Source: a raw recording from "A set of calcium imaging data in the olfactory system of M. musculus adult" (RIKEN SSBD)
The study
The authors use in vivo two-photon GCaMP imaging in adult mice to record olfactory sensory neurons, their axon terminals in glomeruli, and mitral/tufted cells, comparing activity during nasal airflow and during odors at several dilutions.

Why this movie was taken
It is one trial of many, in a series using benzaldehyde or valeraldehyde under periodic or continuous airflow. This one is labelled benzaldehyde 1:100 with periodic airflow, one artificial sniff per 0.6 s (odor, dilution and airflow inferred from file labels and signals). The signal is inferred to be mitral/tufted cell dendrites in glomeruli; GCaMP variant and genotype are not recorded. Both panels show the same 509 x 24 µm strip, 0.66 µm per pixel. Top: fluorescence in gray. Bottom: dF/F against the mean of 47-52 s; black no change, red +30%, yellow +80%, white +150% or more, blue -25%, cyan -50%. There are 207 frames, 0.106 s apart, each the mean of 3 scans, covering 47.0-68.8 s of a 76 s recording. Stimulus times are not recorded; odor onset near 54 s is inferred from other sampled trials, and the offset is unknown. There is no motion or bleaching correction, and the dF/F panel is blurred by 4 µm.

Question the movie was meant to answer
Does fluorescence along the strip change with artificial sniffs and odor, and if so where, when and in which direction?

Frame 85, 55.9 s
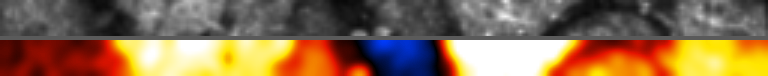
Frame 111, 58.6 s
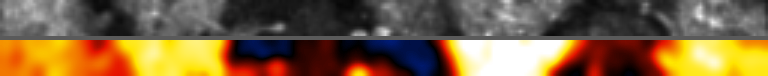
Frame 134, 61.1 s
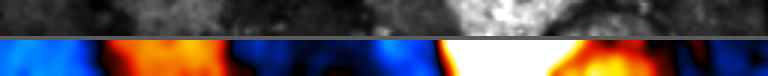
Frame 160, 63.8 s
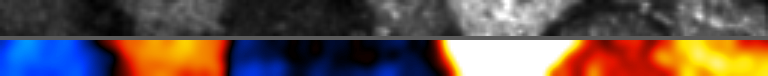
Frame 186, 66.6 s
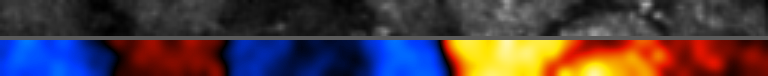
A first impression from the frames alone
Late ignition into a sustained state that outlasts the odor-bound responses by seconds. Seen: after weak rises on the first sniffs, the whole domain jumps past the top of the scale at 55.8-55.9 s. It stays there, apart from sniff dips, beyond the 60.7 s break that stops its neighbours, and is still about +60-105% at 68.4-68.6 s. The same domain made a brief, fully formed burst at 50.5 s that ended within 0.4 s. Inference: the tufts can ignite together, but only accumulated odor input turns a short burst into a sustained state. Recurrent excitation, slow receptor deactivation and lingering odorant are all possible. Other odor-driven domains pause or fall in the same seconds, so lingering odorant would have to act selectively, for example on a high-affinity receptor.

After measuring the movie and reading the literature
Smell response starts late and fades slowly
In both of two recordings with benzaldehyde, and none of four with another odor, one odor-processing unit of a mouse olfactory bulb switched on strongly only at the third sniff and stayed active for more than 7 seconds after the odor apparently ended, pulsing with the sniffs while it faded; the cause was not tested.

The decisive tests, odor concentration, receptor input to the same glomerulus and dilution, could not be run. What follows is a description with an inferred cause.

The first reader saw one glomerulus (G3) respond late to benzaldehyde and outlast its neighbours. This holds in 2 of 2 benzaldehyde trials and 0 of 4 valeraldehyde trials. G3 gives about 1 unit on each of the first two sniffs and 5.5 on the third, then climbs to about 9. All 21 sub-regions cross threshold in one frame, so "together" is supported, although shared input would also do this. After the inferred odor end G3 reaches its maximum, then declines with a time constant of about 6 s and is still active when the file ends. Averaging, drift, saturation and display scaling do not produce this; the excerpt does hide the end of the tail.

The stronger idea, a self-sustaining state, is not shown. From 62.4 s, 11 peaks per trial follow at about the sniff period and decline linearly (R2 0.98-0.99), with no switch-off. Persistence is shared: G2 carries on through the break, the dome is stronger after offset and the right glomerulus resumes at half strength. Spontaneous bursts are small and variable, not a ready-made high state.

I favor sensory input that accumulates and clears slowly, at about 65%. Glutamate imaging already shows slow facilitating rises and prolonged tails in the input to these cells (PMC8059884), and a preprint reports delayed, accumulating responses to nasal metabolites of esters and aldehydes (PMC13684750). In the tail, G3 and G2 fire 0.15-0.24 s later in the sniff cycle. The valeraldehyde tail of the right glomerulus is level under periodic flow and falls under continuous flow, as clearance by flow would predict, though in another glomerulus and odor.

Several measurements go against the simplest form of this. G3 and G2 cannot be reading one washing-out concentration through fixed curves: at onset strong G2 goes with weak G3, and in the tail weak G2 goes with strong G3, in both trials. G3 needs its own slow input or a memory. G3 starts last, unlike a merely high-affinity receptor. Its activity never reaches zero between sniffs, and for about 1.3 s around the break its peaks leave the sniff clock, 0.42-0.53 s apart. The right glomerulus also lags in valeraldehyde, so delay is not special to long tails. I therefore keep a latch in the bulb at 10%.

The source paper was not found; the file label suggests the trial may be plotted in Figure 8 or S8. What is left as new is this glomerulus's combination of third-sniff onset, a tail over 7 s and a later phase: a new case of a known kind.

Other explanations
1. Enzymatic product such as benzoic acid or benzyl alcohol: a sub-case, about 30% of the total. For: late start, accumulation over sniffs, own time course, later phase. Against: sniff modulation is still 20-39% of the mean; benzaldehyde did not appear in the preprint passages searched. Test needed: the product given directly, or enzyme block.

2. Changed lateral inhibition delaying G3 at onset and lifting it after offset, about 12%. For: G2b/G2c fire first and fall as G3 ignites; G3 troughs rise from 4.4 to 7.4-7.9 as the right glomerulus falls. Against: does not by itself supply 7 s of drive.

3. Recurrent ignition or latch inside the bulb, about 10%. For: steep third-sniff jump, simultaneous in 21 of 21 sub-regions; late-on/late-off hysteresis against G2; non-zero floor; off-clock peaks in the break. Against: linear sniff-locked decline with no switch-off, variable small spontaneous bursts, tails in other glomeruli. Common sensory input would also make sub-regions rise together.

4. Slow receptor deactivation in G3's sensory neurons, about 10%. For: explains the floor and hysteresis. Against: several glomeruli have tails; late onset is not explained. Test needed: receptor terminals.

5. Motion, focus, saturation, slow indicator or processing, under 2%.

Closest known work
Nearest opened: PMC8059884, glutamate imaging on mitral/tufted dendrites. Same: slow "facilitating" rises, and prolonged increases returning slowly after odor offset; glutamate and calcium patterns correlate at r 0.87-0.90, so input can supply such dynamics. Differs: other presentations and glomeruli. Left as new: this benzaldehyde glomerulus combining third-sniff onset with a tail over 7 s, and its later sniff phase in the tail.

PMC13684750 (preprint, opened): nasal metabolism of esters and aldehydes gives delayed, accumulating, weakly sniff-modulated responses, including in mitral/tufted dendrites. Differs: awake mice; no benzaldehyde or long tail in the passages read.

PMC13066794 (opened): mouse glomerular mitral/tufted activity after offset, mostly inverted relative to the odor response. Differs: G3 stays in the same direction.

PMC6597857 (opened): mitral excitation can outlast sensory input, within one inhalation.

PMC3761593 (Patterson 2013, odor afterimage; unavailable) and Matsumoto 2009 (odor-induced persistent mitral discharge; seen only in a reference list) are close by title; neither was read.

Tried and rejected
- Saturation, duplicate frames, drift and indicator decay as causes. Three-scan averaging and 0.106 s sampling limit phase precision and blur fast onsets, but cannot make a jump of five-fold or more or a 7 s tail. Excerpting hides the end of the tail and gives no stimulus times. Display offset inflates amplitudes, not timing. Out-of-focus signal is not separable, but the brightness has sharp borders with neighbours.
- Persistence only in G3: rejected.
- Stereotyped all-or-none bursts: rejected, amplitudes 0.3-1.95.
- One shared washout read by fixed response curves: came out against my first reading.
- Phase delay unique to long-tail glomeruli: rejected, right shifts 0.06 s in benzaldehyde and 0.10 s in valeraldehyde.
- Sniffs stopping in the break: not supported in valeraldehyde, where G1 keeps the 0.6 s clock; cannot be checked in benzaldehyde, where G1 is suppressed.
- G1 recovery mirroring G3 (r -0.98 to -0.99): not specific, as all signals drift monotonically.

